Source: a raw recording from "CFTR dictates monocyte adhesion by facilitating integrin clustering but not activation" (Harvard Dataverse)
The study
The authors ask how the chloride channel CFTR, mutated in cystic fibrosis, affects monocyte adhesion and the integrins involved. Flow-chamber movies were made on three days, with or without the chemokine CCL2 and with 0, 10 or 50 µM CFTR inhibitor.

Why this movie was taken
It is one of several fields from the condition with no inhibitor and no CCL2 (the latter inferred from the folder label), recorded on 2022-09-08 so that cell behaviour under flow could be compared between treatments. 'Rolling' names the assay, not what each cell does. The cells are monocytes, source not recorded (human blood elsewhere in the study). The paper describes a coating of P-selectin and ICAM-1. Single greyscale transmitted-light view with DIC-like relief; nothing is fluorescent, so integrins cannot be seen. Dark bands at top and bottom appear to be channel walls. Flow direction is not recorded for this file (right to left in most of the study); shear stress and time since flow began are unknown. 512 × 512 px, about 0.97 µm per pixel (inferred). 200 frames, 0.3 s apart, 0 to 59.7 s, every third raw frame; no registration or shading correction. No addition during the movie is recorded.

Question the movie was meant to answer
How do untreated monocytes behave on the coated surface under flow, and do any arrive, move along it, stay or leave during the minute?

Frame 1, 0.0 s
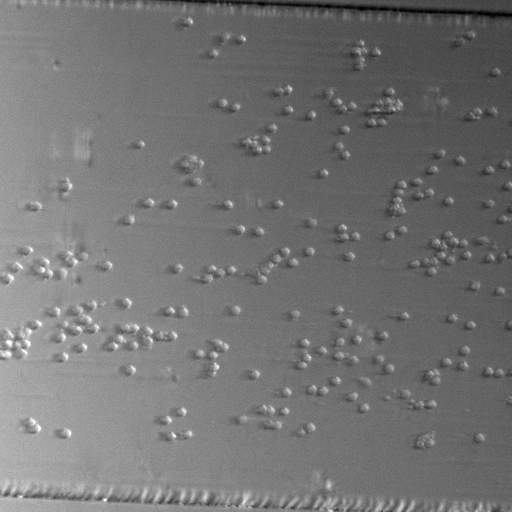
Monocytes have already settled on the floor of a flow chamber that imitates an inflamed vessel wall, so capture began before this recording. In leukocytes generally, PSGL-1 on microvilli forms fast, short-lived bonds with P-selectin. Shear drags the cell forward while bonds break at its rear and form at its front, which makes it roll. Firm arrest needs β2 integrins such as LFA-1 to shift to a high-affinity state and hold ICAM-1, a step that chemokines like CCL2 normally promote, although in neutrophils P-selectin binding can itself activate β2 integrins (PMC9692129). Here CFTR is uninhibited and no CCL2 is present, so the minute tests how far selectin binding and chemokine-independent integrin activity carry these cells.

Roughly two hundred cells, each about 10 µm across, lie between the channel walls. Most are compact and round, with little sign of the flattening expected of spread, crawling cells; a few look elongated or have short projections. Many sit in pairs, chains and clumps. Attached cells may have captured passing ones, a secondary tethering shown for human monocytes through L-selectin and PSGL-1 (PMC6527602), but the clumps could also have arrived preformed. A single frame cannot separate rolling, arrested and loosely resting cells; displacement in later frames, or its absence, will do that.

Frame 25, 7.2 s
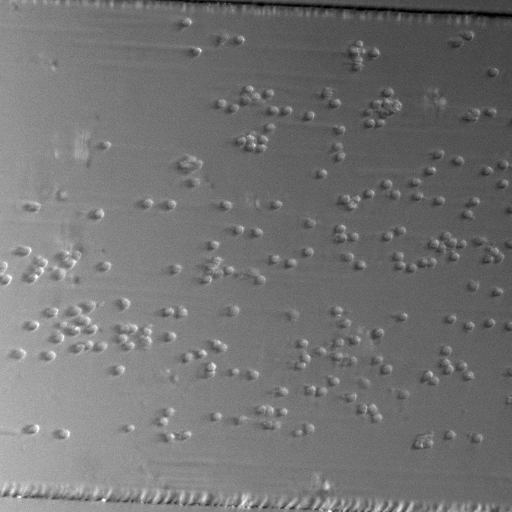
The population splits into many monocytes that hold and a minority that roll. The movers all travel the same way, which gives the flow direction here, toward the left channel end. Most rolling single cells advance about 1–3 µm/s and one small cluster nearer 11 µm/s, crossing to the downstream edge in about 5 s. These speeds suit fast-turnover P-selectin bonds, although the bonds themselves are unseen. Long faint streaks cross most frames, probably cells carried freely above the coating, so the surface is catching only part of the supply.

Roughly seven cells in ten do not move. The micrometre shift they show near 7 s is shared by the whole field, so I read these cells as arrested. Baseline integrin activity could hold them without added CCL2, but so could many selectin bonds.

Clumps also change membership. Rollers from upstream join a stationary pair, then the group loosens and shifts downstream, while a chain in mid-channel breaks up and regroups further along. Contacts between cells are therefore weak and transient, which favours capture by neighbours over rigid preformed aggregates. About ten cells at the downstream edge mostly leave between 2.4 and 4.8 s, some blurred by speed, probably released by shear.

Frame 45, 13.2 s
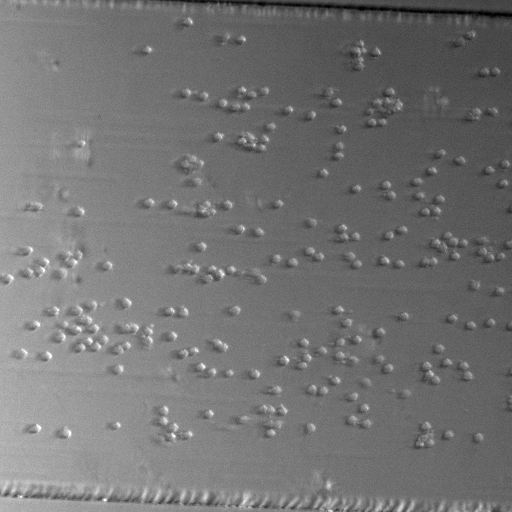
The monocytes now move in a stop-and-go way: slow phases broken by abrupt release, fast transit and recapture. One cell near the upper wall creeps at under 1 µm/s until about 12 s, then jumps about 45 µm downstream by 13.2 s. A small cluster in mid-channel makes two leaps, each braked at an attached cell. It covers about 50 µm between 8.1 and 8.4 s and slows beside the first, then leaps again by 9.9 s, slows at a second, and settles just past it by about 12.3 s, some 140 µm from its start. The leaps, above 100 µm/s, suggest near-complete loss of bonds under shear; the slowing probably reflects new P-selectin or cell–cell bonds, though stickier patches of coating could also do it.

Nearby, a group sheds members that lodge behind a stationary monocyte and form a chain, further supporting capture by neighbours. Other single cells roll at about 1–4 µm/s.

Most monocytes hold; whether integrins or selectins hold them remains open.

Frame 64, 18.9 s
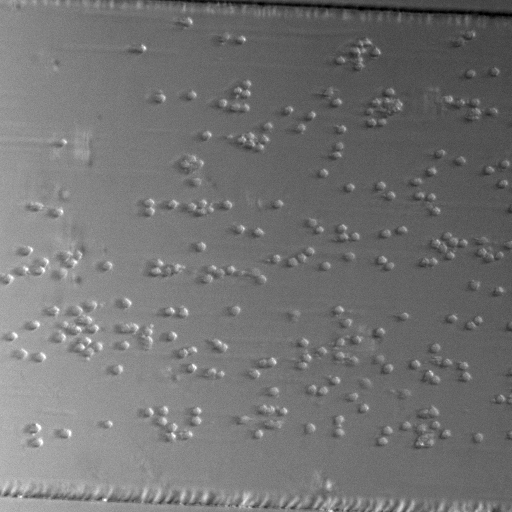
Already-attached monocytes keep serving as capture points, and the groups built this way keep shedding members downstream. Near the lower wall toward the downstream end, a newcomer comes to rest beside a held cell by 16.2 s and is still there at 18.9 s. Another settles against a held mid-channel cell over the same period. Farther upstream, several new cells gather around a stationary clump near the lower wall between about 16 and 19 s. Secondary tethering fits, though held cells could also slow passing ones by disturbing the flow.

Release is uneven within a group. The downstream end of the mid-channel chain breaks away between 16.2 and 17.1 s, its cells shifting over one another, and advances about 20 µm before slowing, while the upstream members hold. Cells nearer the upper wall roll at about 1.5–4 µm/s past three that do not move. Local bond number or integrin state probably differs from cell to cell, but patchy coating remains possible.

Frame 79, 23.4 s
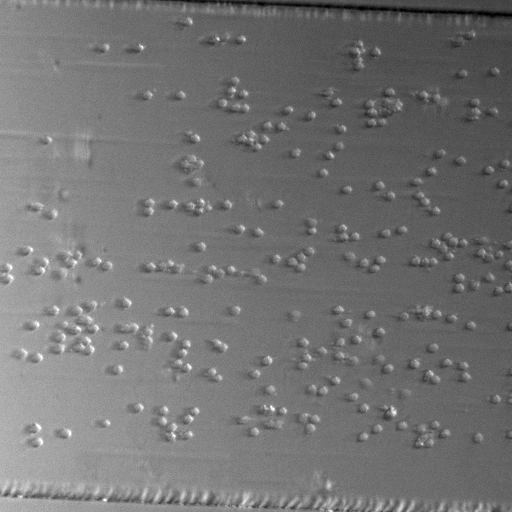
The position of newly captured monocytes now gives better support to secondary tethering. Between 20.4 and 21.0 s a newcomer appears just downstream of a held cell near the upper wall, then rolls away from it at about 5 µm/s. Two others pass a held cell near the upstream end and stop roughly 10–15 µm beyond it by 22.8 s. In other leukocytes, a passing cell bonds briefly with an attached one, loses speed and meets P-selectin just past it. Flow disturbed by the held cell could do the same.

Clumps still move in fits. One near the lower wall slips about 15 µm by 19.8 s, nearly stalls until 21.9 s, then speeds up again, as expected if its shared bonds fail together. Another arrives from upstream at 30–50 µm/s and sweeps past a held cell without dislodging it. That cell's adhesion must resist the collision, perhaps through baseline integrin binding, while most neighbours also stay put.

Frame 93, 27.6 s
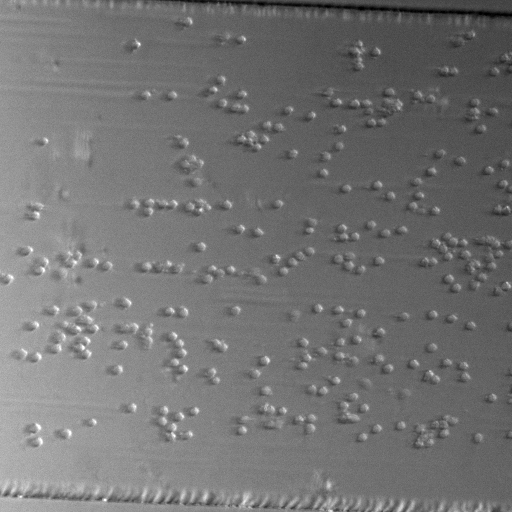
Neighbour-assisted capture continues, while the monocyte clumps show opposite fates. Toward the upstream half, one newcomer appears just past a held cell by 24.9 s and slows almost to rest by 25.5 s. Another arrives blurred beside a held pair at 25.5 s and stops about 15 µm beyond the nearer cell by 26.1 s. Both repeat the downstream stop expected of secondary tethering, though flow disturbed by the held cells remains possible.

A mid-channel clump rocks in place until about 25.5 s, creeps forward, advances at roughly 25 µm/s, then is gone from the spot by 27.6 s. Individual cells beside it stay. Probably a clump catches more drag while only some members touch the coating, so losing a few bonds frees it. A second clump, near the lower wall, travels about 40 µm in fits and lodges beside held cells by 27.0 s.

Near the upper wall, two monocytes roll away from their group at 3–5 µm/s while its other members hold, so adhesion still differs between neighbours.

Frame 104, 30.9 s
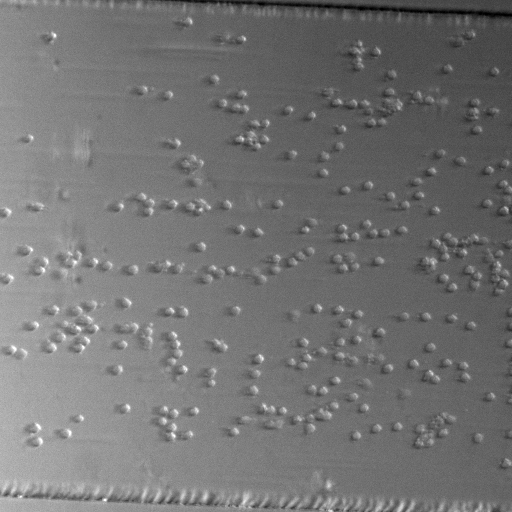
Held monocytes go on capturing newcomers while adhesion fails in single cells and group members. Upstream in mid-channel, a newcomer blurs against a held cell at 29.4 s, is distinct just downstream by 29.7 s and has nearly stopped by 30.9 s, again fitting secondary tethering. The lack of a blurred approach from far away cannot exclude flow shielding by the held cell.

In the crowded upstream group, a small cluster works about 40 µm past its neighbours in fits and lodges against a held pair, probably trading one set of cell–cell contacts for another. Near the lower wall, a clump shifts about 25 µm, mainly by 28.8 s, and strings out into a chain beside held cells.

Near the upper wall, what is probably one monocyte jumps about 70 µm by 28.2 s, then rolls at 3–4 µm/s: bonds lost, then remade without an attached neighbour, so the coating alone can recapture. At the downstream edge, one partner of a pair leaves while the other holds.

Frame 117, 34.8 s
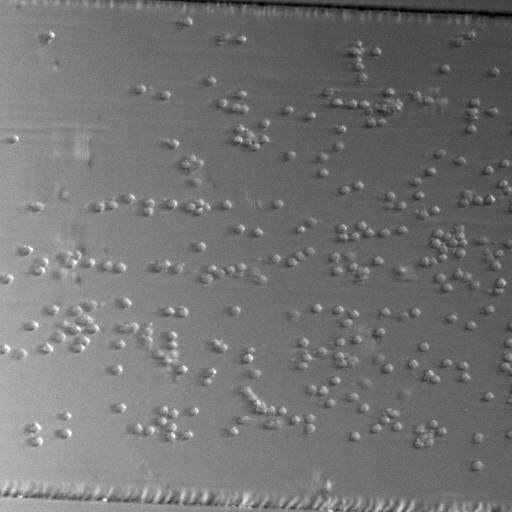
Attached monocytes are catching whole fragments of clumps as well as single cells. Near the lower wall, several cells peel from a chain, sweep past a held trio between 31.5 and 33.0 s, then string out by 34.8 s between that trio and another held cell just downstream. Such stretching fits shear pulling on flexible cell–cell contacts anchored at a few adherent members. In mid-channel, a small cluster leaves the crowded upstream group, passes a held cell without dislodging it, and lodges at another group about 60 µm away by 34.2 s. A third fragment, shed from the clump near the lower wall, slows over about 50 µm beside two held cells.

One newcomer appears blurred just beyond a held cell at 33.0 s, then slows sharply, again fitting secondary tethering.

Isolated cells still roll at about 2–5 µm/s, so selectin-like rolling continues without neighbours. Most others hold through the passing traffic, though their bonds remain unidentified.

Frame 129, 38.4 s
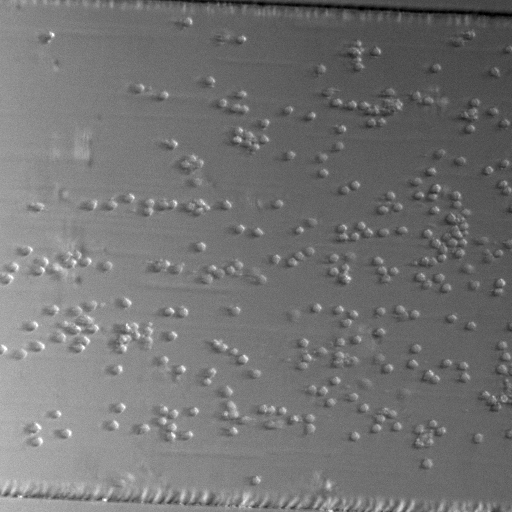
Held monocytes keep regrouping passing fragments, and the largest upstream group is growing. A cluster enters beside that group at about 36 s, slows against its upstream face and by 37.8 s is strung along it as a curved chain. Probably weak cell–cell contacts let the cluster deform instead of bouncing off or dislodging the cells already there. Nearer the downstream end, a loose clump covers about 30 µm, mostly by 36.0 s, and packs against attached cells, where it nearly stops. Near the lower wall, the upstream arm of a chain collapses downstream into a clump by about 35.4 s, while three members of the chain hold.

Beside the lower wall, several newcomers appear at 35.4 s and linger for about 2 s. By 38.4 s only one remains, so this capture was short-lived, as selectin-like bonds allow without firm integrin arrest.

Near the upper wall, one cell leaves the end of a group, jumps about 20 µm between 36.3 and 36.6 s, then rolls at roughly 7 µm/s while its nearest former partner stays: it was slowed again without a neighbour, but not stopped. Most others hold.

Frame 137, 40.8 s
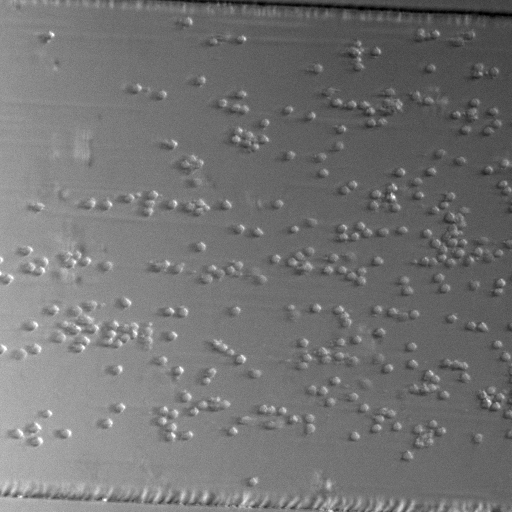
Held monocytes now act as a series of catch points, so a fragment released at one site is caught at the next. In mid-channel, a small clump breaks away from its neighbours after 38.7 s and moves about 35 µm in roughly a second. It lodges against a three-cell chain by 39.6 s. Three cells just upstream then release between 39.6 and 40.5 s and stop about 25 µm on, near where that clump had been, while a fourth member of their group holds. The first departure could have removed shielding from flow, but coincidence or unseen collisions are equally possible.

Higher up, another cluster slides about 40 µm and packs around a held trio. Near the upstream end, a train of newcomers arrives by 39.3 s; some stay beside a held pair and others lengthen a short row.

Isolated cells still roll at about 2–4 µm/s, one near the lower wall at about 8. Most cells hold, so redistribution comes mainly from failing groups, not general detachment.

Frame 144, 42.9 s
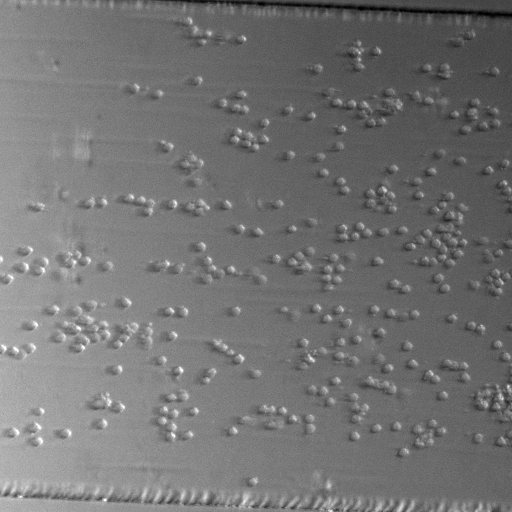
Monocyte clumps that lose adhesion completely can still be recaptured by attached cells. Near the upper wall, a small group holds until 41.4 s, then probably is the blurred cluster that covers about 200 µm from 42.0 s and lodges among held cells by 42.9 s. Its speed, above 200 µm/s, implies near-free transport, so several cell–cell or P-selectin bonds must form quickly on contact. Toward the lower wall, another fragment passes a held group and slows about 110 µm on, beside a single attached monocyte, by 42.0 s.

In the large upstream group, upstream members pack against their neighbours by 42.0 s, then a new arm extends downstream by 42.6 s, consistent with shear working cells through weak contacts. Two clumps at the upstream edge enlarge as others arrive, so supply continues.

The isolated cell near the upper wall that was recaptured at 28.2 s sits still until 40.8 s, then speeds up step by step and is gone by 42.0 s. Its hold was reversible even after seconds of rest, and the acceleration suggests bonds lost in turn, not all at once. Others roll at about 1–4 µm/s, while most stay put.

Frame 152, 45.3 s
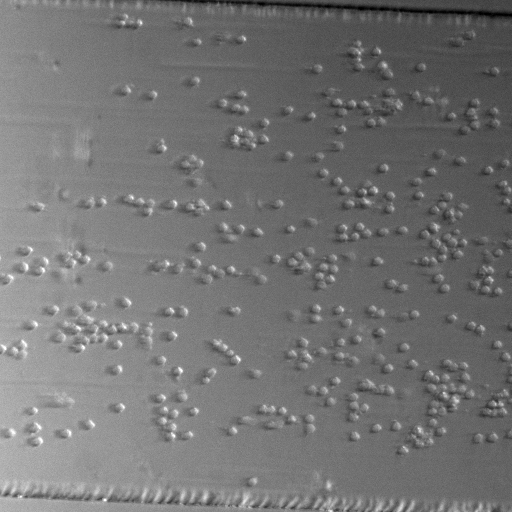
A much larger monocyte clump now breaks up, and held cells catch part of it. At the upstream edge near the lower wall, the clump packs in until about 44.4 s. A fragment of a dozen or more cells then tears off, travels roughly 50 µm, and by 45.3 s is packed among attached monocytes that stay put. Probably contacts between its cells fail before those cells' resistance to drag is exceeded.

In mid-channel, the arm noted earlier seems to detach by 43.2 s, pass a held group at about 100 µm/s or faster, and slow beside another pair by 45.0 s, some 180 µm away.

Near the upper wall, cells that had just lodged leave again by 43.2 s, then nearly stop about 60 µm on by 44.1 s with no attached neighbour, so the coating can also recapture small clusters. Toward the downstream end, another clump releases after 44.1 s and is blurred by 45.3 s, while its single neighbour holds.

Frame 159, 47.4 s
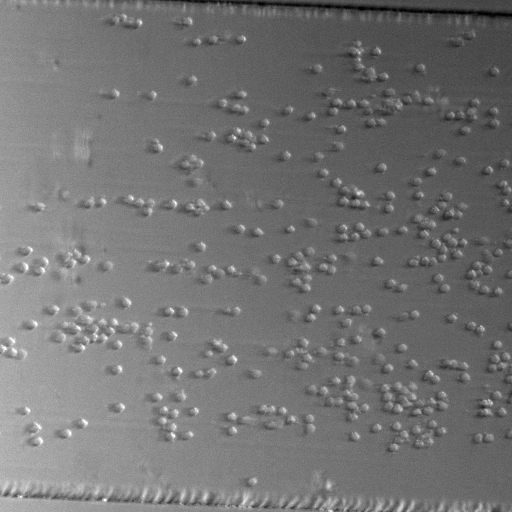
The large monocyte fragment that had just lodged near the lower wall breaks loose again, so its capture lasted only about a second. Its cells bunch into a tall column by 45.6 s, slide past one another, and by 46.8 s have spread beside attached cells about 45 µm on, leaving a short row and a pair behind. Probably shear loads a few anchored members until their bonds or cell–cell contacts fail, and the new layout puts more cells in reach of the coating or neighbours.

The mid-channel cells show the same uneven hold: one end of a cluster swings downstream and moves about 20 µm while its other two members stay. Another small group vanishes from mid-channel; it is probably the one that pauses beside a held cell at the downstream edge at 46.8 s and is gone by 47.1 s, a very brief recapture.

Supply continues, with several newcomers packed below a held cell at the upstream edge by 47.4 s. Single cells still roll at 2–5 µm/s, and most others hold.

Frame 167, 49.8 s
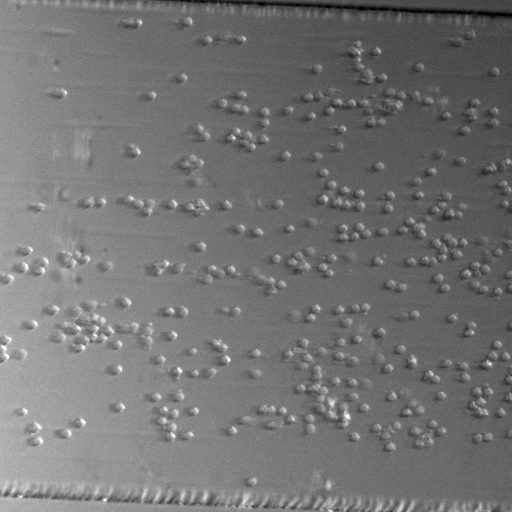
The large monocyte fragment near the lower wall fails a third time, showing that capture by neighbours slows big clumps but does not anchor them. It holds until about 47.4 s, then most of its cells travel roughly 45 µm by 48.3 s and pile onto the next group downstream. The merged mass then slows to roughly 10–15 µm/s, its cells sliding into a tall column. A few members stay behind, so adhesion still differs within the fragment. Probably the pile shares drag across more attached cells while its weak contacts yield.

In mid-channel, a small trio loosens and releases by 48.6 s, and most of it gathers beside an attached cell about 25 µm on. Another clump stretches into a row as its downstream members slip.

Near the upper wall, one isolated cell rolls slowly until about 49.5 s, then jumps some 40 µm in 0.3 s, as expected when its last bonds fail. A nearby pair rolls at about 9 µm/s. Most others hold.

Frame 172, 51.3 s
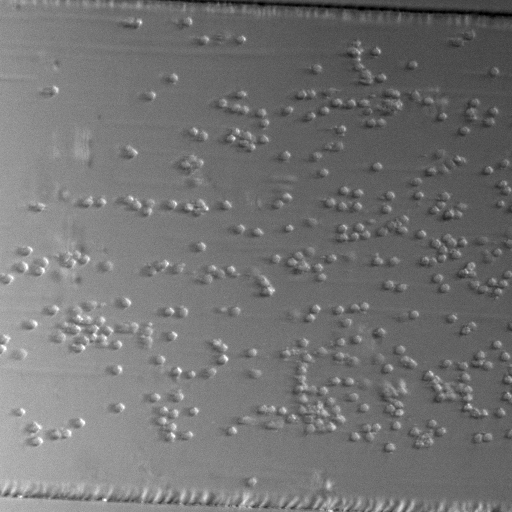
Supply from upstream now arrives as a large aggregate, and attached monocytes again slow it while shear splits it. Near the lower wall, some two dozen or so packed cells are against a held clump at the upstream edge by 50.1 s. The mass then covers roughly 50 µm between 50.4 and 50.7 s, leaving a short row behind, and pauses among held cells. A fragment tears off after 51.0 s and is beside the next held group, about 35 µm on, by 51.3 s. Probably cell–cell contacts fail before the pause can become firm adhesion, as in the earlier fragment.

That earlier fragment now behaves differently: its pile advances only about 10–15 µm, flattening into a broad base with a trailing arm. Its drag may now be shared by enough attached members to nearly stall it, so neighbours can hold large clumps longer than I suggested.

In mid-channel, most of a small group slips about 20 µm while one member stays. Single cells near the upper wall roll at about 5 µm/s, and most others hold.

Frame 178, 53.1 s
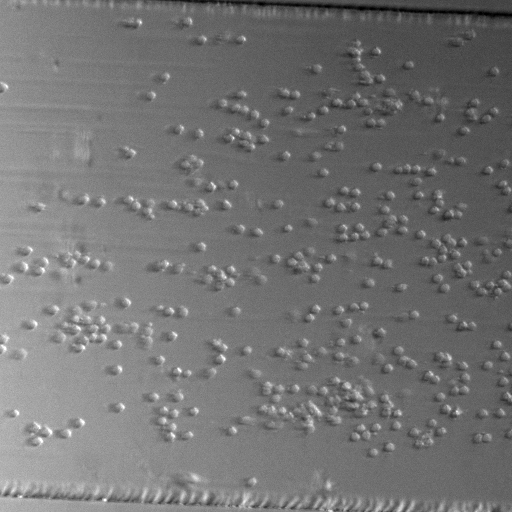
The incoming monocyte aggregate repeatedly stalls, sheds members and regathers, with attached cells acting as brakes. Near the lower wall, the part left upstream releases after 51.6 s and overtakes its own earlier fragment by about 52.2 s. The merged mass then slows to roughly 15–20 µm/s as it packs against the older fragment, leaving several cells behind. That older fragment's arm folds about 30 µm downstream while its base largely holds, again suggesting flexible contacts anchored by a few adherent cells.

A clump beside the lower wall appears just past a held cell at 52.2 s, lingers about half a second, then accelerates away: downstream capture resembling secondary tethering, but without lasting arrest. In mid-channel, a small column moves about 45 µm in two steps and lodges among attached cells.

Near the upper wall, one isolated cell jumps about 40 µm between 51.9 and 52.2 s, then nearly stops at the downstream edge, so recapture needs no visible neighbour. Others roll at about 1–5 µm/s; most hold.

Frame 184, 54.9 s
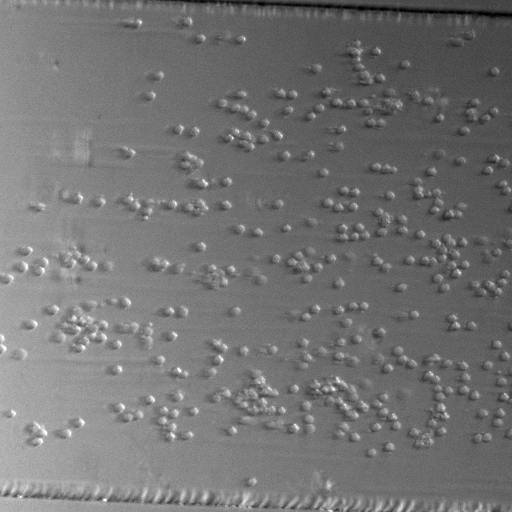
The older clump near the lower wall breaks free again, so its near-stall was not firm adhesion, and my suggestion that neighbours could hold large clumps longer is weakened. It stays packed until about 54.0 s, loosens and advances roughly 50 µm, then bunches up again by 54.9 s, leaving several monocytes behind. Just before this, a small group beside it releases by 53.4 s and slows about 50 µm downstream. The newer aggregate, by contrast, slides only 15–20 µm and stretches into an arch with a trailing arm, probably because some members still anchor it.

One isolated mid-channel cell rolls at about 10 µm/s, jumps some 15 µm between 54.3 and 54.6 s, then nearly stops: bonds lost and remade. The cell that had stopped at the downstream edge is gone by 53.7 s, so that recapture lasted under two seconds. Near the upper wall, single cells still roll at 2–4 µm/s, and most others hold.

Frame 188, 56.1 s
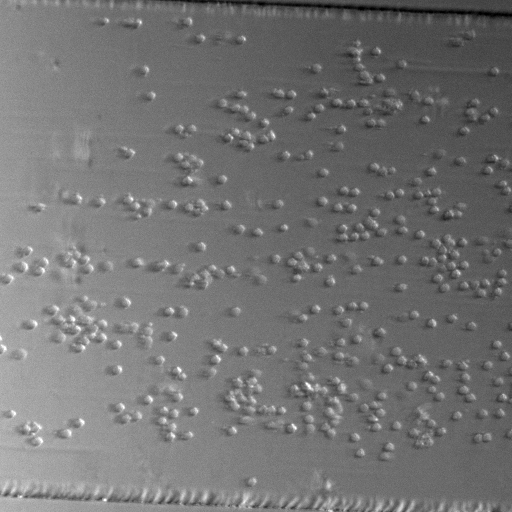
The large monocyte clumps are now yielding piece by piece. Near the lower wall, the older clump advances only 10–15 µm while its packed column opens into a C-shaped chain with a row still trailing upstream. Two cells at its downstream side leave by 55.8 s and probably become the pair lodged beside held cells about 50 µm on. The newer aggregate creeps about 15 µm while its arch parts into a leading cluster and a trailing column. Internal contacts probably fail one at a time while a few adherent members hold. Just upstream, a chain holds until 55.8 s, then its middle swings some 20 µm downstream by 56.1 s.

Single cells move in discrete steps. One near the upper wall jumps about 10 µm between 55.5 and 55.8 s, then stops while its neighbour never moves. In mid-channel, one of a pair slips about 20 µm past its partner by 55.5 s, then rolls at roughly 9 µm/s. Such steps fit loss and quick renewal of a few bonds. Most other cells hold.

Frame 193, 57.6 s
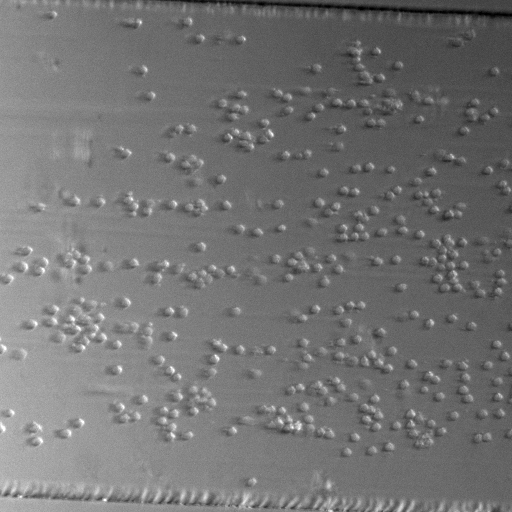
The large monocyte clumps now fail in turn, and the newer one briefly retraces the older one's path. Near the lower wall, the C-shaped clump releases by 56.4 s with no clear resting place, so it was probably swept out; its three-cell trailing row holds. The newer aggregate's leading cluster then tears free, pauses in the vacated space at 57.0 s, and by 57.6 s is packed among held cells about 50 µm on. Its trailing column folds 25–30 µm against an attached cell. Loss of shielding is less likely as the trigger because the departing clump lay downstream, so cumulative bond failure under drag probably explains the sequence.

Upstream, another small group slips about 35 µm and lodges beside a held pair. In mid-channel, the lower members of a clump shoot away by 57.0 s while most others stay.

Near the upper wall, one cell rolls at about 10 µm/s, then accelerates to roughly 70 µm/s after 56.7 s with no neighbour to catch it. Most other cells hold.

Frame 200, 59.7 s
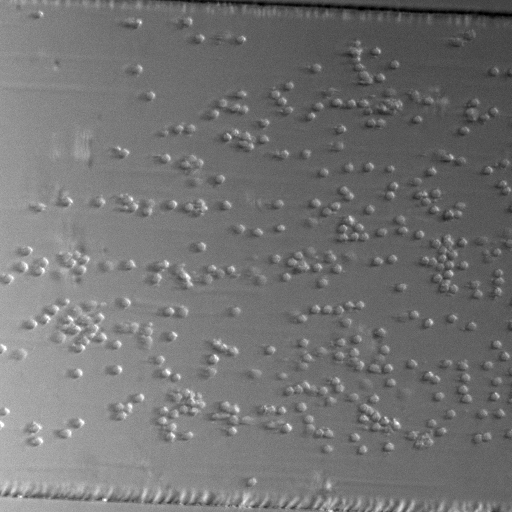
The minute ends with monocytes still arriving, rolling, holding and leaving, so no steady arrangement is reached. The surface now carries about half as many cells again as at the start, so capture has outpaced loss. Near the lower wall, the newer aggregate's parts behave differently. Its leading cluster stays packed among held cells to the end, while the folded trailing part piles into a column by 58.5 s and creeps until 58.8 s. It then tears away and slows about 45 µm on, leaving a few cells behind. Upstream, another small group slips about 20 µm onto held cells.

A newcomer fills a gap just downstream of held mid-channel cells at 59.4 s, which fits secondary tethering. Another stops by 58.8 s some 35 µm past its nearest upstream neighbour, more consistent with capture by the coating itself. Single cells near the upper wall roll at about 2–3 µm/s.

Most monocytes still hold, and about half of the cells seen at 0 s are still in place. Without added CCL2 or inhibitor, capture is efficient but frequently reversible, as expected of selectin and cell–cell bonds; the persistent holders may also use integrin activity, which this movie cannot confirm.

